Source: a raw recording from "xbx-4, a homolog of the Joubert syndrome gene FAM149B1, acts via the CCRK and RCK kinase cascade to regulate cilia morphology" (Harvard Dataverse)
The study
The authors study XBX-4, the worm homolog of the Joubert syndrome protein FAM149B1, in sensory cilia. They film GFP-tagged XBX-4 in live wild-type worms and dyf-18 mutants (DYF-18 is the worm CCRK kinase), making kymographs and measuring particle velocities.

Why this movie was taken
It is one of many recordings of three reporters in amphid, phasmid and AWA cilia. This one shows the head of a dyf-18 mutant, at the amphid cilia. Grey is GFP::XBX-4 from the xbx-4 promoter (promoter and tag order inferred from the file name); dendrites and tissue autofluorescence may also appear. Single plane, one channel (488 nm), 336 frames 0.301 s apart, 0 to 100.8 s; 512 x 512 px at 0.133 µm per pixel, no scale bar. No stimulus is recorded; age, immobilisation and orientation are unknown. Smoothed, fixed contrast with gamma 0.5 (bright spots may clip), no bleach correction, so dimming may be bleaching. Probably motion-aligned by the authors: shifting black edges and whole-image jumps or rotations can be artefacts. The deposit includes recordings filed as not moving or discarded; this file's category is not given.

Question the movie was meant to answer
Where is GFP::XBX-4 in amphid cilia of a dyf-18 mutant, and do any particles move along the cilia?

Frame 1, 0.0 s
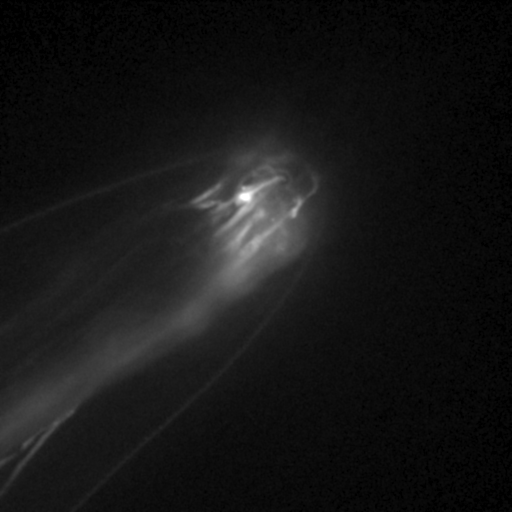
Amphid sensory neurons in the worm's head send long dendrites to the nose, where each ends in one or two cilia; the channel cilia bundle together and reach the outside through a pore. Intraflagellar transport (IFT) builds and maintains these cilia: in wild type, kinesin-II and OSM-3 carry trains outward along the axonemal microtubules and dynein returns them. From other work, DYF-18/CCRK acts with the MAK-family kinase DYF-5 to restrain cilium length and regulate IFT. In mammals, FAM149B1 is linked to CCRK, so this movie asks whether the worm homolog XBX-4 still enters cilia and travels along them without DYF-18.

At the start, GFP::XBX-4 occupies several slender, roughly parallel processes a few micrometres long at the nose, probably cilia and adjoining dendrite endings, so some protein seems to reach cilia in the mutant. One compact patch, over a micrometre wide, far outshines the rest; it could be accumulated protein at a ciliary base or swelling, or several overlapping endings. Thin curved strands toward the tip may be bent cilia or autofluorescent mouth structures. The broad haze behind is out-of-focus tissue or dendrites. One frame cannot distinguish transported particles from static protein.

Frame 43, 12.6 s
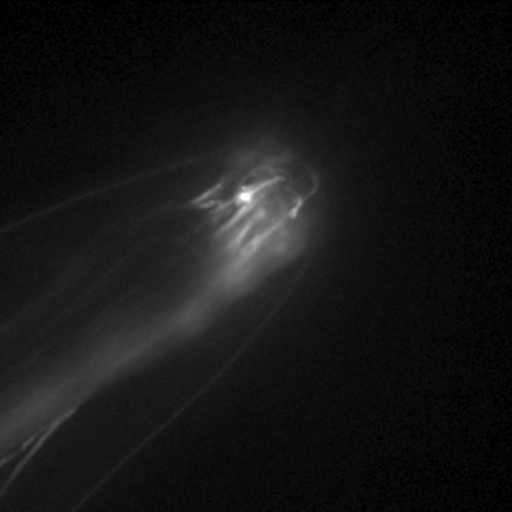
The mutant's sensory endings keep GFP::XBX-4 in essentially the same pattern for 12.6 s, with no visible redistribution among the slender processes. The brightest patch stays at the base of the same tapering process. In wild-type worms, IFT trains move at roughly 0.5 to 1.3 µm/s, so a single train would have travelled about 6 to 16 µm in this time. The patch is therefore not a passing train but a lasting local pool or stack of overlapping endings. If it is a pool, molecules could still be exchanging through it, and clipping could hide small changes in its content.

The steady processes likewise suggest protein that is either held in place or replaced as fast as it leaves. Followed at the full rate of about three images per second, no process carries a spot that advances or returns clearly enough to stand out from ordinary fluctuation. A train carrying about a tenth of the local signal should have stood out. Weaker trains would be lost against the bright, crowded background, so faint transport could still be running.

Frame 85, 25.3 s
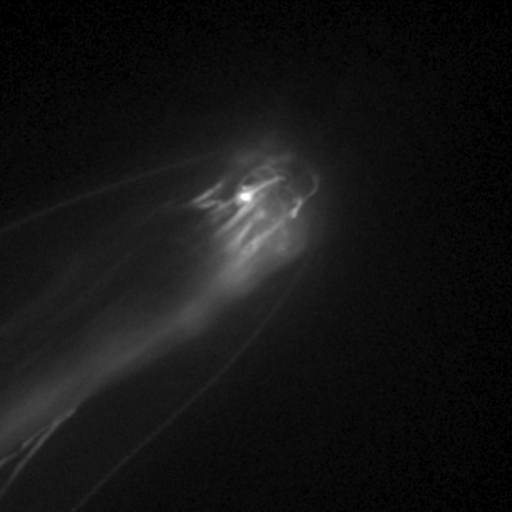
The GFP::XBX-4 distribution stays steady in the mutant's endings through 25 s. The brightest patch remains beside its tapering process, and the neighbouring processes keep their outlines and much of their relative brightness. None visibly lengthens, shortens or fills. Endings have lost roughly 7 to 20% of their signal since the start and the surrounding haze about 11%, so bleaching with slight focus drift explains the loss better than one ending draining into another. Stable binding to the axoneme or membrane could explain the steady pattern, as could balanced entry and exit, including transport by particles too faint to see individually.

A small group of short processes behind the bright patch converges toward a faint strand running back along the head, probably cilia meeting at the end of a dendrite. If so, XBX-4 lies along the cilia as well as near their bases without DYF-18. That strand and the diffuse tissue signal look slightly weaker now, more likely from bleaching or a small focus change than from protein leaving the dendrite.

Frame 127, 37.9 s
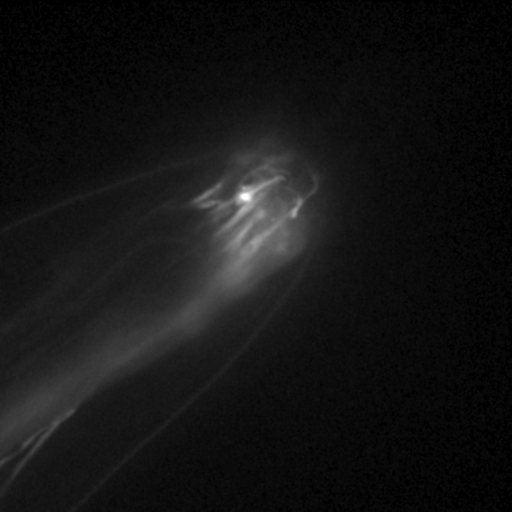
XBX-4 remains at a steady distribution in the mutant's sensory endings. The brightest pool stays beside its tapering process, and the neighbouring endings keep their lengths and most of their relative brightness through 37.9 s. Amphid channel cilia are typically about 7 µm long, so at wild-type IFT speeds a train would cross one in roughly 5 to 15 s. There has been time for several such trips, yet no ending has gained or lost noticeable protein relative to its neighbours. XBX-4 is therefore either mostly bound in place or delivered and removed at matching rates.

A faint spot among the processes near the nose tip varies in strength but stays where it is, so it gives no evidence of a travelling particle. It could be a small stationary deposit, or an ending seen partly end-on. The endings and surrounding tissue dim slightly together, which fits bleaching better than XBX-4 leaving particular cilia. No spot can be followed along any process at the full imaging rate, so if trains carry XBX-4 here, each probably adds less than about a tenth of the local signal.

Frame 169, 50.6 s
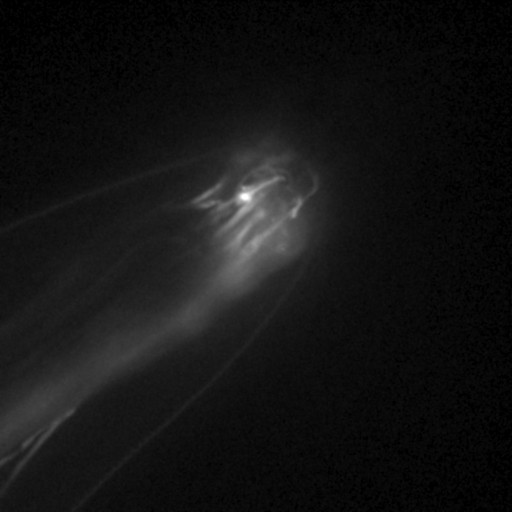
XBX-4 keeps the same distribution in the mutant's sensory endings through 50.6 s, half of the recording. The bright pool stays beside its tapering process, and the neighbouring endings neither grow, shrink nor visibly swap protein. Across the first half the endings have dimmed by about 20 to 30% and the tissue haze by nearly 20%. The mutant therefore keeps a stable XBX-4 pattern here, with no sign of progressive build-up or selective clearance over this period.

The faint stationary spot near the nose tip stays in place and dims only as much as the haze around it. It flickers between images, without a matching spot appearing farther along a process, so it behaves like a deposit and not a departing particle. The strand running back from the converging endings is also faint, alongside the tissue haze.

The steadiness still cannot separate bound from exchanging protein: if the whole head is illuminated, cilia and dendrites bleach together, so faint incoming molecules would not stand out. No particle track appears along any process at the full imaging rate, which limits bright trains but not a slow or diffuse exchange. Bleaching one cilium and watching recovery would test that.

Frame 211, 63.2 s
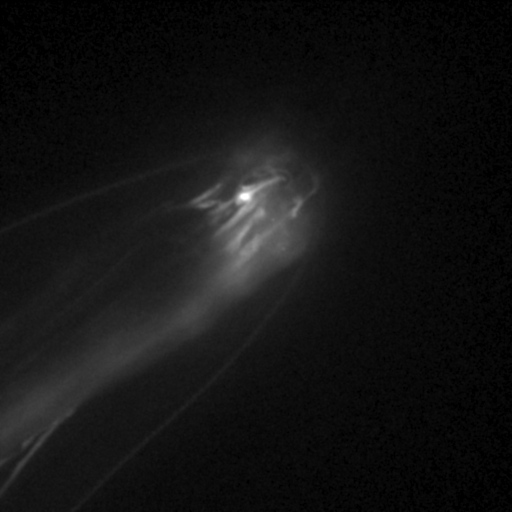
The mutant's endings hold the same XBX-4 layout through 63.2 s, but the head probably shifts abruptly in depth near 62 s, bringing different endings into focus. Within about a second, short processes behind the bright pool become crisper and the pool's flank brightens by about a third. Over the same second the forked ending near the nose loses about a quarter of its signal, and the long process leading to it and the curved strands at the tip also soften. Opposite changes in separate endings, completed together this fast, are unlike bleaching or steady protein loss. The pool looks broader because it sharpens and brightens with its neighbours, so no sudden recruitment is needed to explain it.

The strand running back from the converging endings nearly doubles in contrast and curves away along the head, supporting its identity as a dendrite that still contains XBX-4. Before the shift it had lost about half its contrast while the tissue haze lost only about a fifth, so focus contributed to that fading. The small points near the nose show no track along any process. Such depth shifts could mimic particles appearing or vanishing, so the moment of the shift says nothing about transport.

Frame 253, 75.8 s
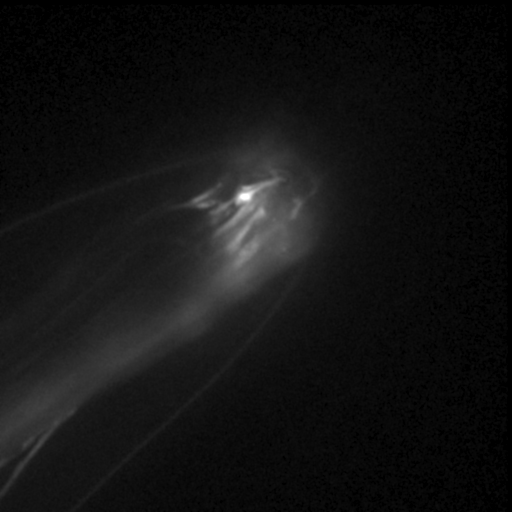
The mutant's endings keep XBX-4 where it was through 75.8 s, while the head probably makes a second quick depth shift near 68 to 69 s and then holds steady. One process beside the bright pool, patchy at 63.2 s, becomes a more continuous, sharper rod just under 7 µm long, and the process running from the pool also gains definition. At the same moment, the forked ending near the nose, the long process leading to it and the curved strand at the tip fade together.

The rod's new continuity is unlikely to be growth, because both its ends were already visible, the change came in a sudden step, and cilia normally elongate over minutes to hours. Nor do the fading structures pass a bright spot to a neighbour, as transported protein might. The sharper rod is about the length of an amphid channel cilium, which supports XBX-4 lying along much of a cilium without DYF-18. No particle can be followed along it once the focus settles, so any moving XBX-4 is faint compared with what stays in place.

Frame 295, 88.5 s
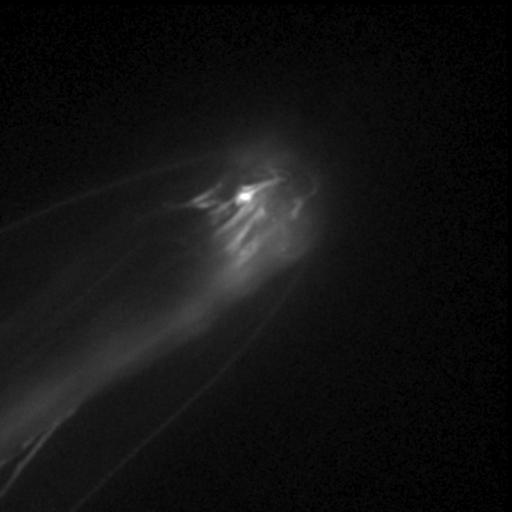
The mutant's endings keep XBX-4 in the same places through 88.5 s. The rod of just under 7 µm beside the bright pool keeps its length and continuity, and the head has held nearly the same depth since about 69 s. Neither the rod nor its neighbours visibly gain or lose protein beyond slow dimming, and the pool does not spread into its tapering process. This again fits protein that is bound or exchanging at balanced rates without DYF-18.

Behind the converging endings, a short faint segment lies beside the curved strand. Both persist through the interval and only flicker in clarity from image to image. These could be two neighbouring dendrites, or parts of one dendrite, seen at slightly different depths. No bright spot advances along the segment to suggest a cargo entering it. One small point near the nose brightens for a few seconds around 84 s and then falls back without moving, so it still gives no evidence of directed transport.

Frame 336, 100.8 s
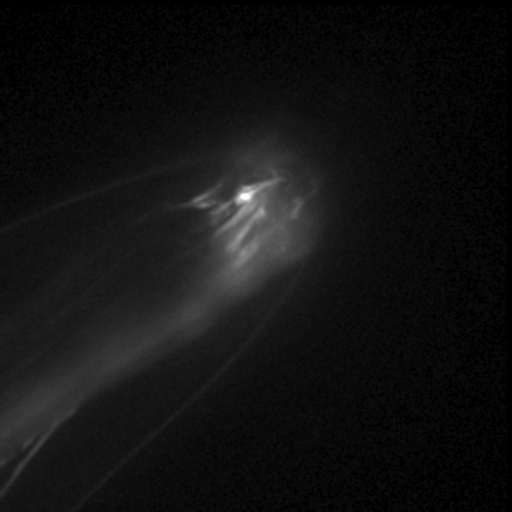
The mutant's sensory endings finish the recording with XBX-4 in the same places as at the start. Through 100.8 s, the bright pool, the rod of just under 7 µm and the converging endings keep their shapes and relative brightness. A third, smaller depth shift probably occurs at about 95 s: within one image the forked ending near the nose loses several percent of its signal while the pool's flank gains about as much. The opposite signs and the speed rule out growth or gradual transfer of protein. Behind the converging endings, the faint segment and curved strand stay essentially unchanged. The curved strands at the nose also soften slightly without any spot moving along them.

XBX-4 therefore probably reaches and persists in amphid cilia without DYF-18, with a large lasting store near one ending. The store could be a ciliary base or overlapping endings. In the steady periods before 62 s and after 69 s, no directed particle can be followed along any process, even image by image, although a train carrying about a tenth of the local signal should have been detectable. Fainter or very frequent trains could still carry XBX-4. Measured against wild type, matched for focus and expression, this would show whether losing DYF-18 alters its transport or amount.

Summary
Amphid neurons build cilia at their dendrite endings in the worm's nose, using IFT motors to carry proteins out and back. DYF-18/CCRK restrains cilium length through DYF-5 in other work, and XBX-4 is reported to regulate DYF-18 (PMC9391949). In this dyf-18 mutant, GFP::XBX-4 occupies slender endings that are probably cilia, plus one much brighter local pool, from 0.0 s. Through 50.6 s the pattern hardly changes while the endings dim by about 20 to 30%, probably mostly from bleaching. The head then probably shifts depth in sudden steps, near 62 s, near 68 to 69 s and, more weakly, near 95 s. At the first two steps the forked ending near the nose fades while a rod just under 7 µm long and the pool become clearer. These opposite, simultaneous changes fit focus better than growth or protein transfer, because no spot passes between the endings. XBX-4 therefore keeps a broadly stable distribution for 100 s, either bound in place or exchanging at balanced rates. No ending visibly fills, empties or elongates.

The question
The movie answers this partly. GFP::XBX-4 lies along several probable amphid cilia and in a concentrated pool beside one of them, as the frames at 0.0, 25.3 and 50.6 s show. The continuous rod at 75.8 and 100.8 s supports protein along much of a cilium. Exact assignment to cilium, ciliary base or dendrite needs a second marker. Kymographs from every frame along seven stretches of process, before 62 s and from 70 to 93 s, show no directed particle above ordinary fluctuation. Artificial particles carrying a tenth of the local signal, moving outward at 0.5 or 1 µm/s, were recovered on every stretch, so trains that bright were probably absent. Fainter, very frequent or pool-hidden movement is not excluded. The same measurement on two wild-type recordings of this deposit gave no convincing track either, partly because those heads move and change focus, so no effect of losing DYF-18 can be inferred.

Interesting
1. One pool far outshines other endings throughout. It could be XBX-4 accumulated at a ciliary base or swelling, or overlapping endings. A wild-type recording also has one patch far brighter than the rest, at the nose end of its bundle, so a bright patch alone is not a sign of the mutation. Its persistence is clear; its identity is not. A transition-zone marker, optical sections and unclipped wild-type comparisons would locate it, and photobleaching would test exchange.

2. Near the nose, a forked ending and thin curved strands lie apart from the parallel processes (clearest at 0.0 to 50.6 s). They could be misshapen cilia, other neurons' cilia or autofluorescent mouth structures. Faint arcs also outline the nose in the two wild-type recordings, which slightly favours lip or mouth structures for the thinnest strands. I have low confidence in any of these. Cell-specific membrane markers, unlabelled dyf-18 worms and wild-type stacks would separate them.

3. Well behind the nose, a separate group of bright strands persists, with one branch weakening between about 61 and 65 s, across the first depth shift. They may be dendrites containing XBX-4, perhaps of non-amphid neurons. I am only moderately sure they are neuronal, and the weakening is probably focus. A dendrite marker and unlabelled controls would test their identity.

